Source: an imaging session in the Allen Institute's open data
# Motor cortex kept surging while the neuron that earned the water faded

A mouse could bring a water spout to its mouth by activating one chosen neuron in its motor cortex. Mice usually improve at this within minutes. This one began almost perfectly and then got worse. It collected 24 rewards in its first 26 trials and only 34 in the remaining 80.

The surrounding cortex suggests that the animal had not given up. About every ten seconds a scattered group of excitatory cells surged together, on average just as strongly on failed trials as on successful ones. What varied most was whether the chosen neuron came along. It joined the surges at first, faded from them, returned for eleven straight wins and faded again. The session suggests that control of a single neuron can rest on a recurring circuit-wide event, to which that neuron is only loosely attached.

## The circuit and the experiment

Layer 2/3 of primary motor cortex combines input from sensory cortex, frontal cortex and thalamus, and passes its output to the deeper layers that command movement. Its pyramidal cells excite one another sparsely. They also drive inhibitory interneurons that contact many cells nearby. A brain–computer interface poses a sharp question to such a circuit: when reward depends on one cell, how does the brain get that cell to fire?

The recording follows 140 active excitatory cells, 140 micrometres below the surface, in one adult male mouse. The cells carried the calcium indicator jGCaMP8s, which brightens when they spike. Activity is given as a percentage change in fluorescence, after removing the glow of the surrounding axons and dendrites, known as the neuropil. This was the first session in this patch of cortex, but it is logged as the animal's ninth, so the task was probably familiar.

On each trial, a sound opened a window of ten seconds. Whenever the chosen cell, the "conditioned neuron", brightened beyond a threshold, the spout stepped closer, with a delay of about 0.7 seconds. About 13 steps brought it to the position where a lick released water. The task ran for 18 minutes, with a few minutes of rest on either side. At the start and end of the session, a laser stimulated 80 sites one at a time through a light-gated channel, to test how cells influence each other.

In a separate study of ten mice on this task, the conditioned neuron's response roughly doubled within 40 trials, while most other cells changed little (Daie and colleagues, 2026, bioRxiv preprint). The measurements below all come from a single session, in which performance fell.

## 1. The conditioned neuron fired within a wider surge

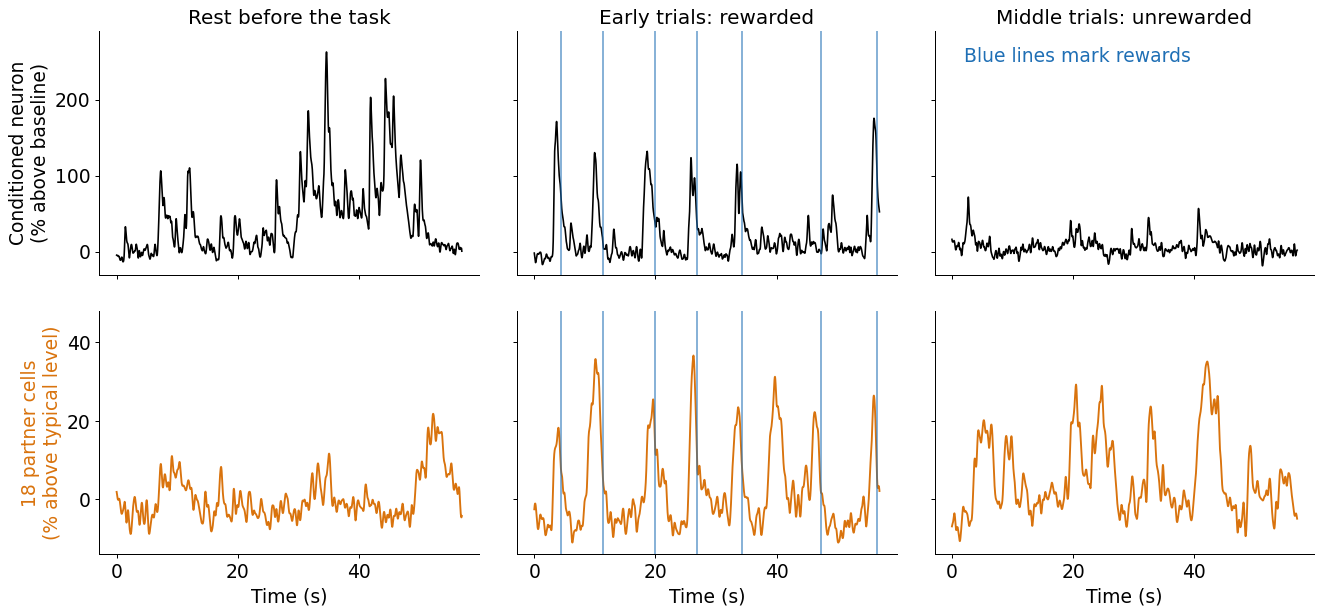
The conditioned neuron won rewards with brief bursts, which typically began 1.6 seconds before the water. No other cell was as strongly tied to that moment, as the task all but guarantees. But 24 of the other 139 cells also became reliably more active just before reward. Six of them were active during drinking too. The other 18 are called partner cells here.

The partners were spread across the field and lay no closer to the conditioned neuron than other cells did. They rose together in distinct surges, meaning swells in their average activity that lasted at least half a second and stood well clear of its usual level. The task contained 109 surges, six per minute. A typical one lasted two seconds and raised the partners' fluorescence by 27%, while the neuropil across the field brightened by about 10%.

The figure shows about a minute from each of three states. In its busiest minute of rest, on the left, the conditioned neuron bursts largely alone. In early trials, in the middle, it usually rises with the partners, and water follows. Later, on the right, the partners carry on while the conditioned neuron barely stirs.

Surges were about three times as frequent in the task as outside it. They were scarce in the short rest beforehand, but the partners swelled about twice a minute during both long stimulation periods, independently of being driven by the light, though with a much weaker rise in the neuropil. A full surge appeared on the very first trial, so it did not have to be learned that day.

The likeliest source is a shared input that accompanies some action, such as a push, a postural shift or a bout of whisking. Movement-related activity is widespread in the mouse brain and especially strong in motor regions (Wang and colleagues, 2025, Nature Neuroscience). Even silent patches of tissue brightened or dimmed by a few percent during surges, as if the brain shifted slightly. Such a shift may inflate the weakest responses, but the surges contained real firing: the partners' distinct calcium events were at least eight times as frequent within them as between them. No record of body movement was available here, so reading each surge as an "attempt" is an interpretation.

## 2. The partners surged just as strongly on failed trials

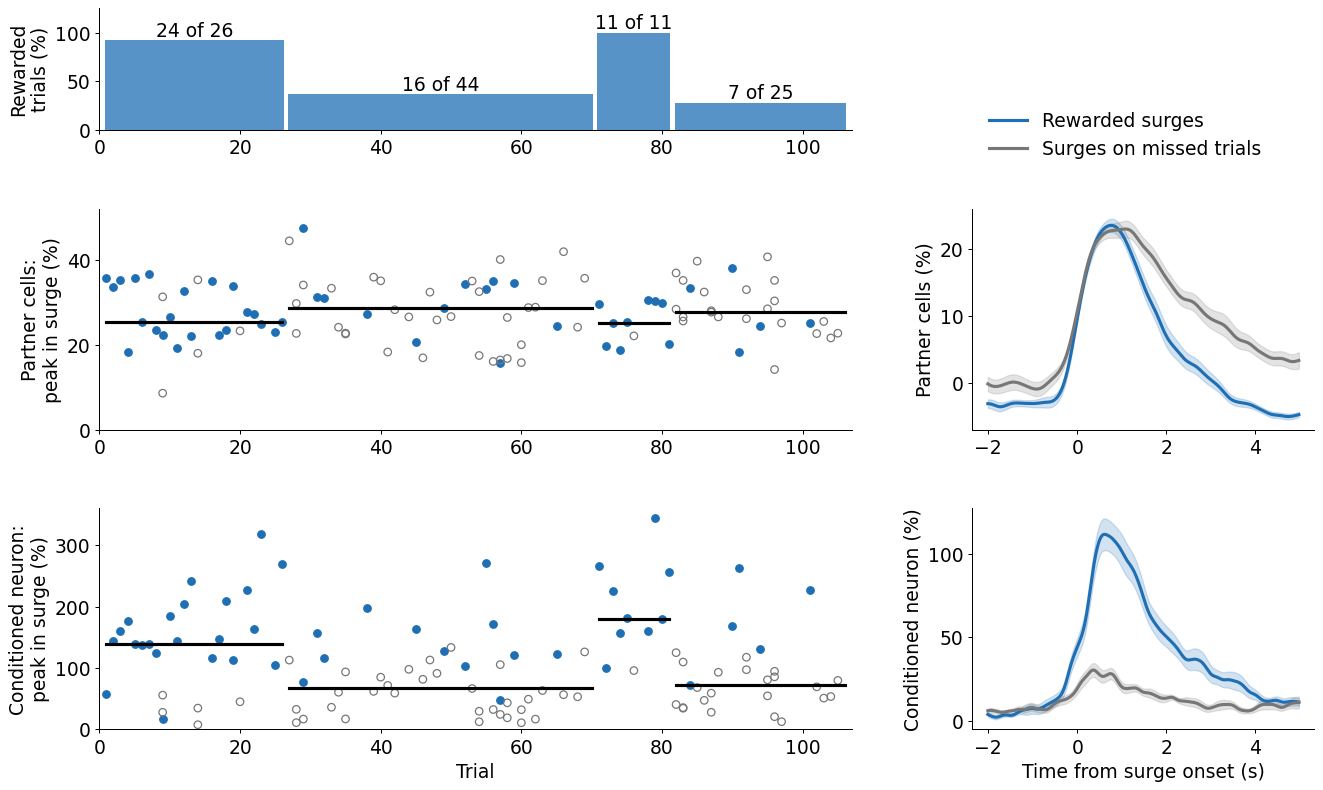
Surges occurred on 39 of the 48 missed trials and on 50 of the 58 rewarded ones. The partners peaked at a median of 28% on missed trials and 27% in rewarded surges. The conditioned neuron peaked at 54% and 160%. Its failure on misses follows from the rules of the task, but the partners' indifference to the outcome does not. Across all surges, the size of their response said little about the size of its response, with correlations of only 0.1 to 0.2.

The session falls into four stretches, drawn by eye from performance. The mouse won 24 of 26 trials, then 16 of 44, then 11 of 11, then 7 of 25. Over those stretches, the conditioned neuron's median peak in a surge swung from 138% to 66%, up to 180% and back to 72%. The partners held at 25%, 29%, 25% and 28%. In the figure, filled dots are rewarded surges, open dots are unrewarded ones, and black bars mark these medians.

The surges were not a sensory response to the spout, because they occurred on seven of the nine trials in which it never advanced. Nor did they depend on how the partners were picked. A group chosen from the first 26 trials alone surged on 38 of the 46 later misses.

Success came in runs. A streak of eleven wins would arise by chance in about one of 700 reorderings of the last 80 trials. The conditioned neuron's response in one surge also predicted its response in the next, with a correlation of 0.29. Some state that outlasted a single surge therefore influenced its recruitment.

Two mechanisms could do this. The cell's excitability, or the inhibition it received, may have drifted. Or the mouse may have varied its action in ways that mattered greatly to this cell and little to the group average. Two observations lean towards the second. In the first half second of a surge, before the spout moved, distant neuropil brightened by 8.5% when reward followed and only 6.2% on misses. This early rise weakened in both slumps, recovered in the streak and tracked the conditioned neuron's response, with a correlation of about 0.4. And the partners' steady average hid changes among cells. Several strengthened or weakened over the task, and one of the most responsive cells did the opposite of the conditioned neuron, responding nearly twice as strongly in the slumps. Failed surges were thus not simply winning surges with one cell missing.

## 3. A sinking baseline probably cost rewards

Part of the decline may have a plainer cause. In the published protocol, the spout follows the cell's absolute brightness against a threshold set before the task, and here that brightness sank. Between bursts, the conditioned neuron was 14% dimmer in the last 80 trials than in the first 26. The typical cell dimmed by 5%. Against a fixed threshold, a dimmer cell needs a bigger burst to move the spout.

A simple threshold rule applied to the cell's brightness reproduces 91% of trial outcomes, which allows an estimate of the cost. Undoing the dimming common to all cells would have raised the 34 later rewards to only 38 or 39. Restoring the conditioned neuron's own baseline would have raised them to roughly 50 to 65, recovering between a third and two-thirds of the later misses. Yet the early bursts were large enough that, equally dimmed, they would still have won about 21 of the first 26 trials. Dimming mattered mainly once the bursts had shrunk.

That extra dimming could be bleaching, a small shift in focus, or a real fall in the cell's background firing. The recording cannot separate these. Dimming does not explain the swings, however. Burst sizes here are measured against the current baseline, and the winning streak came when that baseline was 2% lower than in the preceding slump. The cell produced its largest burst of the task during the streak.

The session is therefore poor evidence that the mouse could not learn. If the dimming was optical, the task quietly grew harder just as the neuron began to respond less dependably.

## 4. In the task, the neuron's bursts lined up with the surges

Large bursts, those exceeding 75%, occurred 4.3 times per minute in the conditioned neuron during the task. The earlier rest gave a similar 4.7, but nearly all of those bursts came in one two-minute spell. In the later rest and the two stimulation periods, the cell burst spontaneously only two to three times per minute. The task may therefore have raised its output, though only to a level it could also reach at rest.

The population's overall activity changed little. The median cell produced 1.5 detectable calcium events per minute at rest and 1.4 during the task. Activity was sparse and unequal. About 2% of cells were clearly active at any moment between surges and 4% within them, and the busiest tenth of cells supplied roughly a third of events. Single spikes often escape detection, so these are lower bounds on activity.

The clearer change was in timing. During the task, 60 of the conditioned neuron's 78 large bursts fell within half a second of a surge, in windows that covered only a third of the time. Its correlation with the partners rose from 0.08 at rest to 0.39 in the task, and was already 0.64 in the opening minute and a half.

The correlation was still 0.36 in the rest just after the task. A weaker trace remained in spontaneous activity during the final 21 minutes of stimulation, between 0.1 and 0.25 depending on which cells count as partners, against about zero in the matching period before the task. This might look like a memory, but leftover attempts would explain it as well as new synapses would. The cell seems to have at least two sources of drive, one that fires it at rest and one that it shares with the partners.

## 5. Surges were self-timed, and began before the neuron's burst

The cue did not trigger surges at a fixed delay. Only eight cells reliably increased their activity at the start of a trial, and the conditioned neuron was not among them. The first surge of a trial began a median of 2.8 seconds after the cue, with the middle half spread from 1.5 to 4.7 seconds.

This wait lengthened from 1.7 seconds in the first 26 trials to 3.3 seconds afterwards. Falling motivation may therefore have played some part, even though the partners' surges kept their size. Slowness did not itself cause failure, since the wait during the winning streak was 3.0 seconds.

Around winning bursts, the neuropil reached half its rise 0.2 to 0.35 seconds before the conditioned neuron. The partners also led it slightly, by about 0.15 to 0.2 seconds, and some consistently rose earlier than others. The conditioned neuron thus appears to join an event that is already under way. These leads are only suggestive, because calcium signals rise at different speeds in different cells and can be faster in fine processes. They cannot distinguish a common input from activity handed along between cells.

## 6. Surges ended as the spout arrived, and licking cells took over

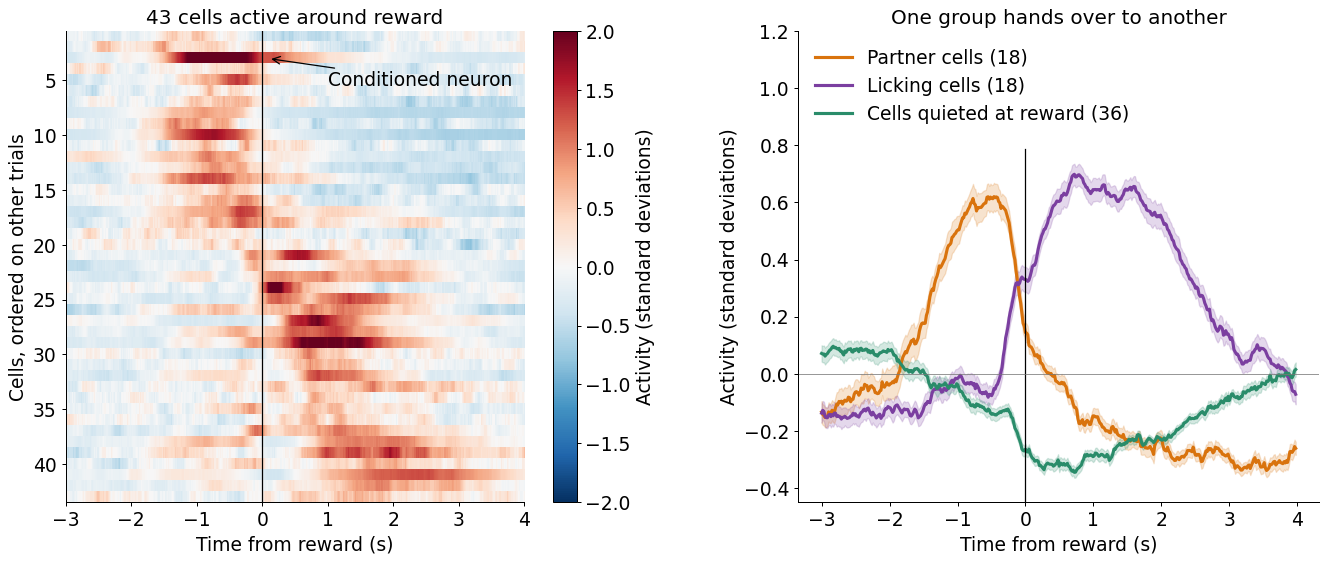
Surges on missed trials dragged on for a median of 2.7 seconds, whereas rewarded ones ended after 1.7. The cut-off came before the water. The partners had already fallen to half their peak 0.1 seconds before delivery, as the spout made its last steps and the mouse began its first lick. Between 1 and 3.5 seconds after reward, surges occupied just 1% of the time.

A separate group of 18 cells began to rise as the partners fell. Their peaks spread from just before the water to about two seconds after it, in an order that was moderately repeatable between alternate trials, with a rank correlation of 0.58. Another 36 cells, a quarter of the population, went quieter than usual during drinking, as did ten of the partners.

Four near misses hint at what the second group responds to. On those trials the spout stopped about one step short and the mouse licked without reward. These were the only misses on which any licks registered. The group rose on all four, by about two-thirds as much as after real rewards, and it hardly responded to unrewarded surges in general. Four trials are few, but they suggest that licking, or the spout's closeness, can drive these cells without water.

The circuit thus switches between two largely separate populations. A reasonable guess is that the mouse senses the approaching spout, abandons one action and starts another. Local inhibition could sharpen the switch, but interneurons were not recorded.

## 7. Forcing the neuron to fire did not start a surge

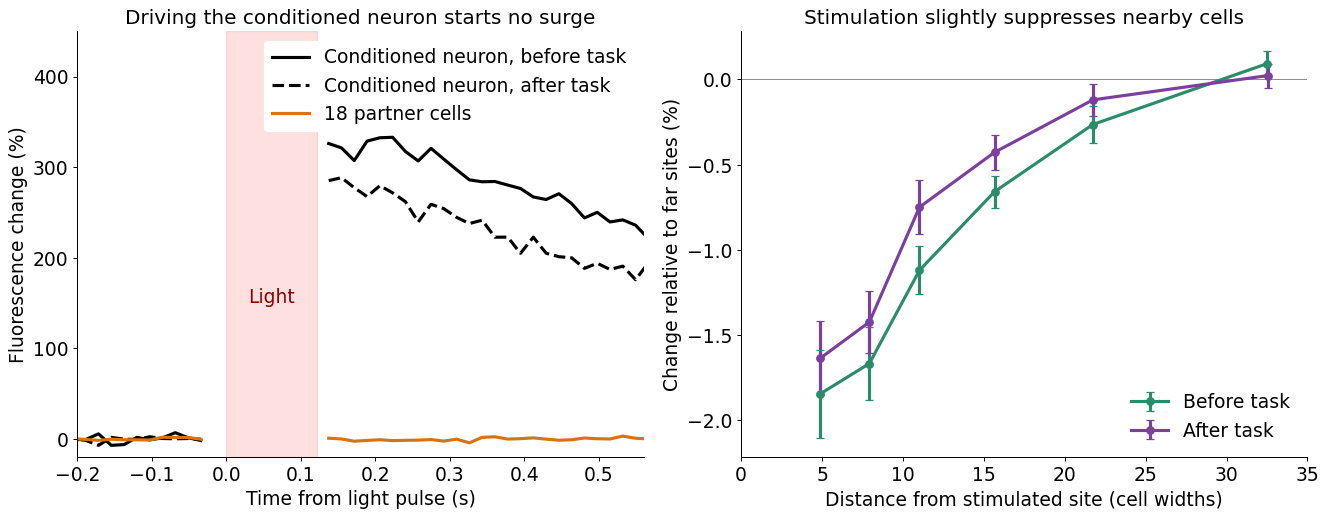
Could the conditioned neuron ignite its partners? The laser drove it on all 46 pulses, to an average of 299% before the task and 245% after, well above a typical winning burst. The partners changed by −0.6%, with a standard error of 0.7%, against the 27% of a natural surge. Stimulating three of the other cells active before reward did not excite the conditioned neuron either. These tests were made outside the task, when the circuit may be less easily ignited.

Detectable excitation between cells was very rare. Roughly half the sites reliably drove a cell at the target, giving some 5,000 pairings with cells more than three cell widths away. No more than five pairings showed excitation both before and after the task. Repeated suppression was also rare in single pairings, though about three times as common as chance. Effects below 6 to 10% would mostly be missed, so this does not count synapses.

On average, cells 3 to 12 cell widths from a stimulated site dimmed by 1.3% relative to distant stimulation. This held at 75 of the 80 sites. The drop was 3.1% when a cell had just been active and 1.1% when it had been quiet, as expected if inhibition removes ongoing spikes. Similar suppressive surrounds occur in auditory and parietal cortex (Khoury and colleagues, 2025, Journal of Neuroscience), and they probably arise when pyramidal cells recruit local interneurons.

One result complicates that reading. Suppression was no greater where the visible target responded more strongly, and was about as strong at sites with no reliably responding target. Light also activated some immediate neighbours, and probably unseen cells above and below, so the surround is best credited to a small cluster of cells, although a direct effect of the light was not ruled out.

The task left no clear mark on these influences. The surround measured 1.5% before and 1.2% after, a marginal difference that accompanied a 12% weakening of direct responses. The average influence of distant sites on the conditioned neuron did not detectably change. Daie and colleagues found connection changes across days of successful learning, and their absence after one faltering session does not contradict that.

## What the session suggests

In this mouse, a scattered group of layer 2/3 cells surged from the first trial, kept surging through long runs of failure, and stopped when the spout arrived. The conditioned neuron earned water mainly when it joined a surge, which it did best when the neuropil rose most strongly. Driving it outside the task did not start one.

The broader guess is that an experienced animal brought a ready-made action to the task, and that this action happened to recruit the chosen cell. That would give immediate success with no new learning, and it would also make success fragile. A somewhat weaker or altered action, together with a modest loss of brightness, could break the link to reward while many surrounding cells went on surging.

